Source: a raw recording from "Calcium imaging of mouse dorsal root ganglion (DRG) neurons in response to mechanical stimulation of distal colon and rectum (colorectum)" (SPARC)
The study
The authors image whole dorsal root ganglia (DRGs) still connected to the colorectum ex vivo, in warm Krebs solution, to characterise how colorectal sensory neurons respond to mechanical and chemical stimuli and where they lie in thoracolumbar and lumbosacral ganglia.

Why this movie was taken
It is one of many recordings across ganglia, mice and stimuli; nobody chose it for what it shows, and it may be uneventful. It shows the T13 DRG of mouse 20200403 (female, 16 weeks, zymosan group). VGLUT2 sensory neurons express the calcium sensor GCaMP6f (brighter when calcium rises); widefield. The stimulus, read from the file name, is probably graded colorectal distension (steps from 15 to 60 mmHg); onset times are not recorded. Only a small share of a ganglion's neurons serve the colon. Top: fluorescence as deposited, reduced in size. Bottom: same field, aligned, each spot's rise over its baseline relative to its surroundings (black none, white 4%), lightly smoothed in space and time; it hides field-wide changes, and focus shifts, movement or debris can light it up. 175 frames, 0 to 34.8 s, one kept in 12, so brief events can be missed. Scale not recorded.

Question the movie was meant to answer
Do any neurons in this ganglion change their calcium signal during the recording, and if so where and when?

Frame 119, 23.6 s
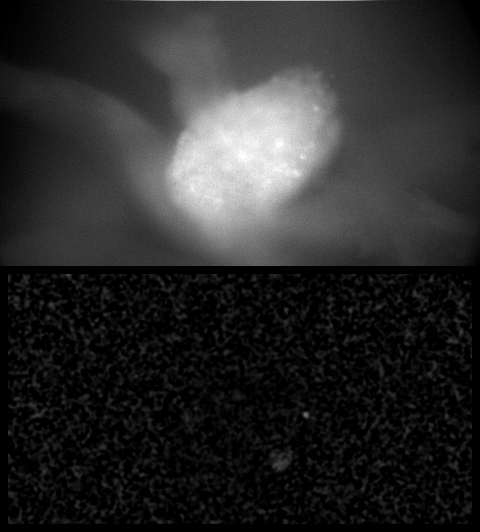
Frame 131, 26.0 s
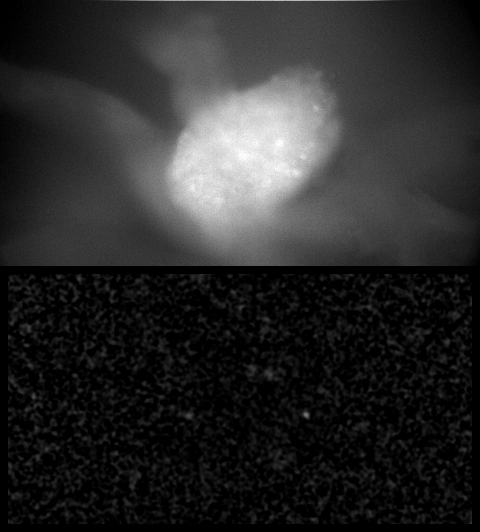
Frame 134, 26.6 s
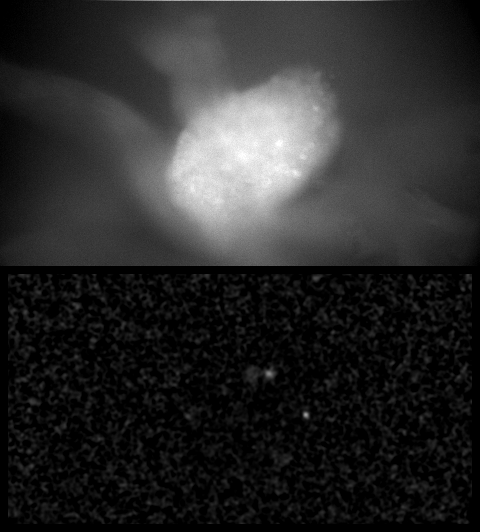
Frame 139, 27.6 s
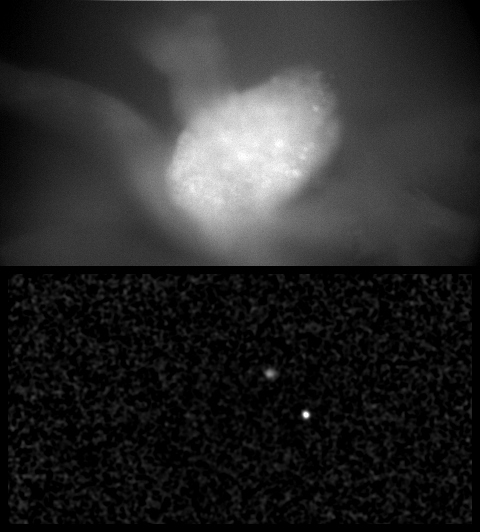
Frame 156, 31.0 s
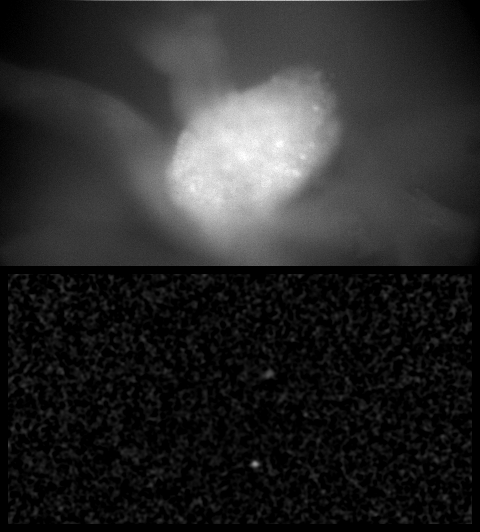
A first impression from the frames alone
Flank neuron may keep one burst rhythm of about 1.2 s through both its separate bursts and its strong plateau. Seen in frames and logged in the notes: peaks at 23.6, 24.8 and 26.0 s, arrival at the top of the display range at 27.2-27.4 s, then small renewed rises near 28.6 and 29.4-29.6 s. Extending the 1.2 s spacing predicts 27.2, 28.4 and 29.6 s, so the late ripples fall close to the same beat, although the tissue moved back near 24.4 s and shifted again near 26.0 s. Inference: the cell may have an intrinsic burst oscillator (membrane oscillations in an inflamed, sensitised neuron) whose spikes per cycle rise, rather than firing in direct proportion to stretch. A rhythmic outside drive, such as gut contraction or a perfusion or pressure pump, could give the same beat. Few cycles were seen, the plateau is clipped, and the second bout from 31.6 s does not clearly keep the rhythm.

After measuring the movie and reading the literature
Steady beat fails during neuron's bright plateau
One small sensory neuron really flashes several times, glows strongly and flashes again; its early flashes are about 1.2 seconds apart, but that spacing is not kept while it glows, so a strict internal clock is not supported, though a loose rhythm cannot be ruled out.

Tests that came out against my own reading come first. Five of 7 peak intervals from 22.2 to 29.6 s lie within 1.2 +/- 0.2 s, and the detrended spectrum peaks at 1.25 s, as strongly as in only 4-6% of irregular-firing simulations. I earlier said there was no such peak; that came from a scan dominated by its edge and is withdrawn. Tests the intrinsic-clock claim needs but that cannot be run here are the full-rate trace, a stimulus log, and recordings with the pump off or nerve cut.

The cell itself is real. A fixed compact spot in the deposited fluorescence brightens at about 22.2, 23.6, 24.8 and 26.0 s, reaches 9.4% at 27.4 s, decays with ripples, and fires again to 10.5% at 34.0 s. The raw spot is unclipped, so the plateau can be examined.

There the proposed beat fails. The plateau spectrum peaks at 0.7 s, and its share of power near 1.2 s is lower than in all 800 simulated tight clocks, though irregular firing gives as little in 25%. Of the three predicted times only 29.6 s is a peak. Phase does not carry into the second bout. A loose rhythm with 0.1-0.15 s jitter is not excluded and fits the three windows somewhat better than pure Poisson firing (3-4% against 1%), though peak timing alone does not separate them. The simulations rest on parameters I chose, on one cell in one movie, and on several tests.

What sets the timing is untested. Sideways tissue shift also has power near 1.1 s over the same window, but step edges shape it and its correlation with the cell is weak. Tissue shifts form four blocks, repeated in sibling recordings, which I infer are the published pressure steps. The cell is weak in block three and strong in block four, yet also bright in the gap and after release. It is silent in 2 of 2 other same-plane recordings, where a quarter-strength signal would have shown. So calling it a high-threshold colorectal afferent is only a guess; sensitised or spontaneous firing is a live rival.

The nearest paper opened, PMC7991386, describes this kind of distension response and its merging at high rate, and does not mention rhythm, bursting or zymosan. Periodic firing in injured ganglia is known. I conclude: events confirmed, strict clock through the plateau not supported, loose rhythm undecided, mechanism untested. Processing did not create the events, but sparse sampling leaves few cycles.

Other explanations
1. Strict 1.2 s clock kept through the plateau: about 3%. Rejected in the plateau in 800 of 800 simulations, given my kernel and rate model. 2. Loose rhythm near 1.2 s, intrinsic or not: about 15-20%. For: a check-32 spectra and the early-regularity plus late-match score, seen in about 3% of Poisson and gamma runs and 16% of tight-oscillator runs. Against: the phase does not carry over, and at 0.1-0.15 s jitter the peak-timing statistics fit no better than Poisson (window match 0.04-0.07 against 0.04-0.05). No test here separates intrinsic from driven. 3. Rhythmic outside drive: about 5%. Ganglion mean and background do not peak in the band (2.0 and 0.95 s), but sideways displacement over 22-30 s does peak at 1.1 s and at 1.0 s in the early part. It is weak evidence: step edges at 24.6 and 26.2 s shape it, other windows without flank activity reach similar shares (0.38), correlation with the cell is only -0.23, so drive is not excluded. 4. Sensitised, delayed or spontaneous discharge: about 35%, overlaps the best explanation. 5. Timing by pressure edges: about 25%, overlapping; signal rises across the 24.6 and 26.2 s jumps (1.2 to 3.2%, 2.4 to 4.1%) but not across 31.0 s in the next second; later rise at 31.6 s. 6. Motion or debris: about 3%; four earlier jumps changed the signal by no more than about 0.6%.

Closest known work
PMC7991386 (opened), nearest: same preparation and sensor, 5-s distension steps, classes by threshold, transients merging at high rate; no rhythm claim. Left as new: only a possible loose rhythm in one cell, unproven. PMC6513768 (opened by keyword): same group, single-spike transients resolved up to 4 Hz; no keyword match for burst, rhythm or oscillation. PMC3081829 (opened by keyword): compressed rat DRG has periodic (39.6%) and non-periodic (60.4%) spontaneous fibres and membrane oscillations; injured A-type cells, not a colon-attached ganglion. PMC11017743 (opened by keyword): spontaneous calcium transients in DRG of mice with inflammatory pain in vivo; notes slow sensor kinetics hide firing detail; no rhythm match. PMC12140901 (search abstract only): clustered firing after nerve injury; here one cell.

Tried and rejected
CORRECTED: my first report said there was no 1.2 s spectral peak. That was wrong: the scan in a check ended at 3.0 s and was dominated by slow change at its edge; with detrending and a 0.5-2.0 s scan the 22-30 s peak is at 1.25 s. The claim that no field measure shared the period was also too strong (sideways shift). A check's spectral score compared equal maxima and was uninformative, so a check replaced it. A check's simulation was discarded because its smoothing removed real peaks. The a check peak finder also picks noise peaks in baseline (9.5 per 10 s), in data and simulations alike; observed peaks for 22-30 s do not change at stricter thresholds. The late-match score (0.38) is near the tight-oscillator median (0.42) and exceeded by 18% of Poisson runs: against my reading. Simulation rates, kernel and amplitude were chosen by me after seeing the data, and several statistics were tried without multiple-test correction. Pooled intervals in other T13 cells have median 1.4 s (21 intervals, IQR 1.2-1.8, preselected below 3 s). Not possible: full-rate trace, stimulus log, pump-off or nerve-cut control. COULD PROCESSING MAKE IT: the events are in the raw panel, so the bottom panel's ratio and smoothing did not create them; clipping hid the plateau's structure; keeping one frame in 12 can alias drive faster than 2.5 Hz or miss spikes; the short excerpt gives few cycles; the time scale itself is uncertain.

